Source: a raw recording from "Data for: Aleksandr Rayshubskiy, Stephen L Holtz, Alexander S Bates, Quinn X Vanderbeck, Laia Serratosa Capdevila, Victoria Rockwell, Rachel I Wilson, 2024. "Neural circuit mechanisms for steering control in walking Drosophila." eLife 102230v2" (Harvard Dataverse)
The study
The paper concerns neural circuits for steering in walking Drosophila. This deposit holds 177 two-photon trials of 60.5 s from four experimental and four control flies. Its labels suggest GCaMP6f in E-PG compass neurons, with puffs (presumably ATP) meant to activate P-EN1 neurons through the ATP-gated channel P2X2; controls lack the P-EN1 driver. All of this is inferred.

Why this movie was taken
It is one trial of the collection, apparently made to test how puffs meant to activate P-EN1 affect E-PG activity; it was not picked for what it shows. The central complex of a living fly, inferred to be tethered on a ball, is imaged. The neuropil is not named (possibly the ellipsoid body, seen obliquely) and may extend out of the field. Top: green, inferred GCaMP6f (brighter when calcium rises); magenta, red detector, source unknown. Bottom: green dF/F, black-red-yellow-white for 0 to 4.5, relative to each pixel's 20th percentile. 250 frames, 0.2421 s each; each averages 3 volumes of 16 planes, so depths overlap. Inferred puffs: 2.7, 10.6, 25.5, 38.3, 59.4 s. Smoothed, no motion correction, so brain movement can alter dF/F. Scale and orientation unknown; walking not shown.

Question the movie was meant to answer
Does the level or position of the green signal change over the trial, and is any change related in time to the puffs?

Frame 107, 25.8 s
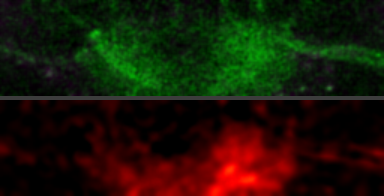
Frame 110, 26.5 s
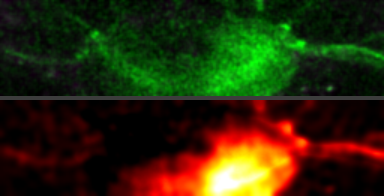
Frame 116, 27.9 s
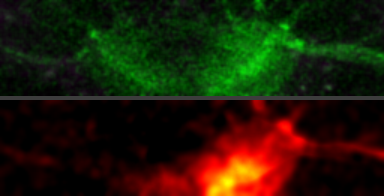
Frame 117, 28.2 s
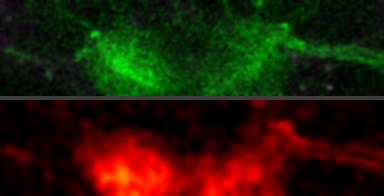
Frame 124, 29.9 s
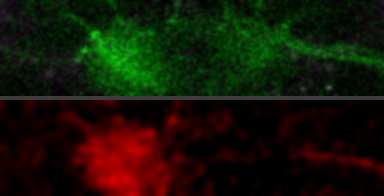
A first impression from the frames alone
A strong puff-recruited E-PG bump is abruptly replaced, and the winner overshoots. Seen: the recruited flank rebounds briefly at 27.7 s and is still at a dF/F near 2.5 to 3 at 27.9 s. One frame later both flanks are active, with the opposite flank already higher. The opposite flank then reaches about 3.5 at 28.4 s and is still high at 29.2 s, well above its pre-puff level of about 1. No puff is inferred. Known: ring attractors with broad inhibition can switch when competing input exceeds a threshold, and E-PG amplitude can rise with turning. Inference: this could be a fast corrective turn, a sensory anchor winning once ATP drive falls, or rebound from inhibition. It is the tallest event in the movie away from puff onset, so it bears on what restores heading after a forced shift.

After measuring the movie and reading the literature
Displaced compass signal snaps back, briefly brighter
About two and a half seconds after a puff pushed the fly's internal compass signal to a new position, the signal returned within about half a second to where it started and was briefly about two and a half times brighter than before; such returns are what the source paper describes, and a bright snap-back of this kind followed 1 of the 17 large puff-evoked shifts checked.

The decisive test, ball velocity, is not in this deposit view, so why the bump came back, and why it came back brighter, is untested. The sweep-versus-swap test I could run did not decide.

E-PG compass neurons hold one bump of activity whose position stands for heading. A puff at 25.5 s moved it from the left flank to the lower right. At about 28 s it left the right flank and reappeared on the left, much brighter than before. Left dF/F goes 0.12, 1.56, 2.54 over frames 116-118 as the right goes 1.90, 0.88, 0.33; the pre-puff left maximum was 0.88. Image shifts are within about 0.6 px in these frames.

Averaging of three volumes and slow indicator decay could have produced the frame with both flanks lit: with decay removed, the right flank gets almost no new drive. They could not produce the change of flank or the extra height. Averaging over depth leaves a small focus change not fully excluded. I first thought extra midline activity showed a sweep; with one rule for all events it appears in 3 of 3 fast returns but also in 3 of 4 outward shifts here, and in the first frame of none of 4 in fly 19. A bump landing near the midline and drifting would look the same.

The source paper describes the sequence: ATP on PEN1 neurons makes the bump jump, and a compensatory turn returns it by the shortest path in 40% of trials, with variable delay. In the four puffed experimental movies here, 17 puffs shifted the bump by more than 45 deg; 13 were followed by a return, 6 within 2.7 s. Fast returns from the lower right to the left flank were 3: this one and two in fly 19. The control movie is a weak comparison, since its bump was mostly already at the usual position.

What is left is the overshoot. Only 2 of 13 returns exceeded twice the pre-puff level, and the other travelled slowly round the ring after a weak bump; the two matched returns reached 1.1 to 1.8 times. Published E-PG amplitude rises with turning speed (PMC5440168) and would give about 1.8-fold here, against 2.5 to 2.9 measured. In these movies, away from puffs, height did not rise with phase speed (Spearman -0.04 to -0.61), though noise biases that test. Equal suppression after the 10.6 s puff gave no such burst, which counts against simple rebound.

A corrective turn is the best account, about 65% likely. A switch, a visual anchor or rebound remain open. As it stands this is one vivid example of a return the paper already reports.

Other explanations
1. Switch between two competing bumps, without passing through the positions between (about 18%). For: one to two frames, two humps at frame 117, and a landing slightly nearer the midline followed by small drift (left centroid x 128.5 to 122 px) could also produce the midline excess. Against: the two humps are mostly decay and averaging. Not excluded at 0.24 s per frame. It is also compatible with a turn.
2. Rebound from inhibition of the left flank (about 7%). For: left suppressed about 2 s, then high. Against: after the 10.6 s puff mean suppression in the matched window was the same (0.05 and 0.05) and the right peak larger (3.91 and 3.41), yet left later reached only 0.58; after 38.3 s suppression was weaker early (0.28) and deeper only later, left maximum 1.06.
3. Visual anchor resetting the bump as ATP drive fades (about 7%). Untestable: visual condition not in the record.
4. Unlogged puff (about 1%): all 5 logged puffs here recruit the right flank.
5. Movement or focus (about 2%): shifts small; a small depth change is not fully excluded since depths are averaged, but it would not lower one flank and raise the other in this way.
A spontaneous turn unrelated to the puff is part of the main account and cannot be separated; fly 19 also shows fast jumps without puffs.

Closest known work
Nearest: PMC12279373 (opened, passages), the source paper: same preparation, same jump and return, linked to a compensatory turn. What is left as new: only the transient extra height of the returned bump, seen once.
PMC5440168 (opened, passages): E-PG bump amplitude, not width, rises with angular velocity. Same direction of effect; natural turns, no puffs, predicts less than seen.
Green et al. 2019, cited by the source paper for the method and the corrective turn: not found in the search, not opened.
PMC12321575 (abstract only): more informative cues give a narrower, higher bump. PMC10881397, PMC10881393 (abstracts only): steering from heading and goal signals.

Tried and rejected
- Whole-frame movement, repeated frames, red change: rejected. Static puncta: mostly stable, one left punctum rose.
- Unlogged puff: unlikely.
- Coexisting bumps at 28.1 s: mostly decay plus averaging.
- Sweep on return versus recruitment in place on outward shift: my first version rested on one outward shift. With one rule for all events, 3 of 3 returns but also 3 of 4 outward shifts in this movie show midline excess, several with poor fits (R2 from -1.07 to 0.7 in some first frames). Claim withdrawn.
- Local amplitude-speed relation: came out null or negative.
- Rebound scaling with suppression: not supported after the 10.6 s puff; 38.3 s is not a matched test.
- Overshoot as a rule: 2 of 13 returns above twofold, only this one fast. Automatic ratios after small jumps (control, two fly 22 puffs) were not counted.
- First script failed on an import.

